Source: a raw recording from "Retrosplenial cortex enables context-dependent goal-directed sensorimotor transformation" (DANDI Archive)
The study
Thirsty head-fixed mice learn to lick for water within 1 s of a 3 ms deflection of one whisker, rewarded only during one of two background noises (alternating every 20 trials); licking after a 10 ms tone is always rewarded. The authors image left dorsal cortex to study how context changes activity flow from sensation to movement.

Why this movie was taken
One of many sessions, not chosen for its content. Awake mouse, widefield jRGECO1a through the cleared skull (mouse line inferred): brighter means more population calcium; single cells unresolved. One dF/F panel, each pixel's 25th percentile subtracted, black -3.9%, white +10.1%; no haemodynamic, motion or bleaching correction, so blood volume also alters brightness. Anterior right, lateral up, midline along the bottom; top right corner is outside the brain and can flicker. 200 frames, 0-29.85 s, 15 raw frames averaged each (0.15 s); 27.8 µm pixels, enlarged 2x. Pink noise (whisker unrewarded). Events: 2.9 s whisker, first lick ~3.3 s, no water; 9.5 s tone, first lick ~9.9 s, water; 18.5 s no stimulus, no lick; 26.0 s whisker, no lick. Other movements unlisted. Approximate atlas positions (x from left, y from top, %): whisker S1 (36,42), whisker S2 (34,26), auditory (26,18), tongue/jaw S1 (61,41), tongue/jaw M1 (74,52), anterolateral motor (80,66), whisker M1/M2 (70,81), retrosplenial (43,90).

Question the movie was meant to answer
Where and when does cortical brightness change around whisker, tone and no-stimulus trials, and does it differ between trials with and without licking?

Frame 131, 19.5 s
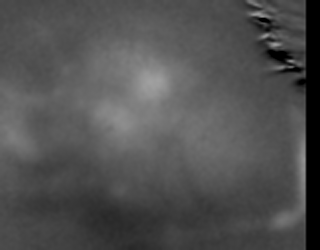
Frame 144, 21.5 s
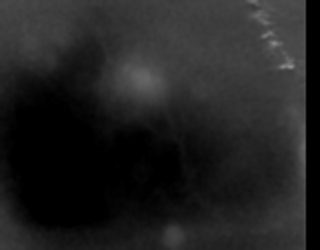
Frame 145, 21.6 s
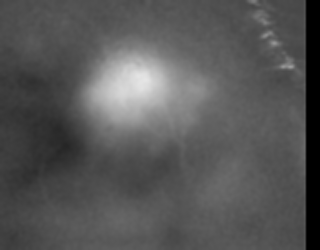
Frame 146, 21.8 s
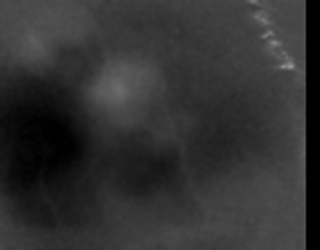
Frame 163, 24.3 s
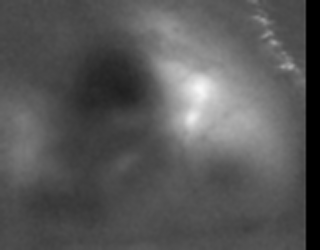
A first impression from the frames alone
Cortex flips between silence and burst frame by frame, possibly an aliased faster rhythm. In the frames, a broad low at 21.5 s, an S1 burst at 21.6 s, a low at 21.8 s and a deeper low at 22.1 s follow within four or five frames; the notes add lifts at 21.9 and 22.2 s and another low at 22.5 s. At 0.15 s per averaged frame this is close to the sampling limit, and some falls are faster than the jRGECO1a decay cited in the notes. Inference: the true activity may be rhythmic at several Hz (quiet-wakefulness slow oscillation, a spindle-like or spike-wave-like discharge, or indicator-line hyperexcitability) and only look like isolated jumps here. Simple up/down alternation does not explain the speed.

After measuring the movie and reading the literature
Resting mouse cortex flickers about three times a second
In one mouse, for about one second with no recorded stimulus or lick, large parts of the cortex dimmed and brightened about three times a second, probably the known slow, large swings of a quiet awake brain, although the brain state and any faster rhythm hidden by averaging could not be tested.

What could not be tested comes first. The first reader's proposal, a faster rhythm aliased into single-frame jumps, needs the 100 Hz frames and their timestamps; the brain state needs face video or field potential. None were available.

What is seen: in one event at 21.3-22.8 s, with no logged stimulus or lick, left dorsal cortex of mouse PB176 alternates between dim and bright within 0.15 s frames. Four troughs are shared by 9, 6, 8 and 7 of 9 areas. Whisker S1 instead bursts once to +6.1%. The outside-brain patch is flat and the dark midline spot barely moves, so this is not lamp flicker. No frames repeat.

Fast-power bursts recur: nine in four of five calcium movies, three of four mice. One tdTomato movie has bursts too, but at least three times smaller. The bursts are not uniformly rhythmic: 12 of 81 area-bursts fit a sine of 2.5 Hz or more, against 5 of 621 other windows, and five bursts have none. Bursts were chosen for fast power, which inflates that contrast. Alternating runs in main-movie areas do not exceed surrogates.

Averaging matters. Fifteen-frame averaging and clipping could make a smooth 3-4 Hz signal look like isolated jumps, and no trough spacing under 0.3 s can appear. A 4 Hz rhythm would show as 2.7 Hz at half size. Averaging cannot easily create these swings from spindle or spike-wave frequencies: 5% survives at 7 Hz and about 22% at 10 Hz, so raw swings would have to be implausibly large (inference). The published indicator half-decay is 150 ms, so half-falls in one frame are expected; main-movie falls need a calcium floor of -7 to -9%, but two other movies need -10 to -11.4%, which is not accounted for.

I prefer irregular delta-range activity of quiet or drowsy wakefulness (70%), with a genuine brief 3-4 Hz oscillation next (20%). Evidence against quiet wakefulness: fast power rises with corner motion in three other movies (rho 0.45-0.63; 0.21 here). My earlier idea that troughs are shared while peaks rotate fits this event but fails across nine bursts (p=0.13), and I withdraw it as a rule.

The nearest opened paper, PMC10592480, reports raised 0.1-6 Hz power at rest in the same indicator; a review describes large low-frequency swings in quiet barrel cortex. Retrieved passages of the source paper do not discuss such bouts. Only an example is left as new. Observation confirmed; cause cannot be told from this movie.

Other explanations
(1) A true brief 3-4 Hz oscillation, akin to visual/retrosplenial bouts: 20%. For: visual 3.2 Hz fit, retrosplenial-visual r 0.93, 12/81 versus 5/621 sine windows, PB189 16.35 s with 6 of 9 areas; 3-4 Hz survives averaging at 51-70% and would display at 2.7-3.3 Hz. Against: 2 of 9 areas here, 5 of 9 bursts with none, surrogate run counts ordinary. (2) Strongly aliased 6-15 Hz spindle or spike-wave: 3%. Averaging passes 3-11% at 6-7 Hz and at most about 22% near 10 Hz, so a 4% displayed swing would need >18% raw. Not tested on raw frames. (3) Indicator-related interictal discharges: 3%. Known events are stereotyped >10% flashes with 0.5-1 s refractory spacing; here largest is 8.3% within a clipped scale and active patterns vary. Spacing is weak evidence because sampling limits it; the line was not tested electrically. (4) Lamp, dropped frames, movement or blood: 4%. Controls argue against lamp and blood; movement correlation above and unseen timestamps leave a remainder.

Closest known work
Nearest: PMC10592480 (opened, passages): Thy1-jRGECO1a widefield in awake mice; 0.1-6 Hz frontal and 1-4 Hz visual power higher at rest, thalamocortical resonance or slow-wave-like activity proposed. Same indicator and band; differs in average spectra by locomotion state. Left as new: only one sub-second example in a task session, no new mechanism. PMC6331430 (opened, passages): large low-frequency Vm swings in quiet mouse barrel cortex; electrical. PMC12894671 (opened, passages): spontaneous roughly 0.5 s 5-Hz V1 bouts, evoked ones shared with retrosplenial cortex; voltage, faster, fewer areas. PMC6181368 (opened, passages): jRGECO1a half-decay 110-180 ms by line. PMC5604087 (opened, passages): aberrant GCaMP6 events. PMC8018737, PMC10790627: search results only.

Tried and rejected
Shared-trough/rotating-peak rule tested over 9 bursts: not supported, p=0.13. Alternating-run excess in main-movie areas: none. A check values were double-scaled by my own file clash; redone in a check. Midline registration gave impossible jumps, discarded. The phase-randomised burst test rejects any non-stationarity, and tdTomato passes it, so it shows clustering, not rhythm. Raw frames, timestamps, pupil and face video unavailable. Claim that falls outrun the indicator: not established here, since the floor is unknown and clipped.

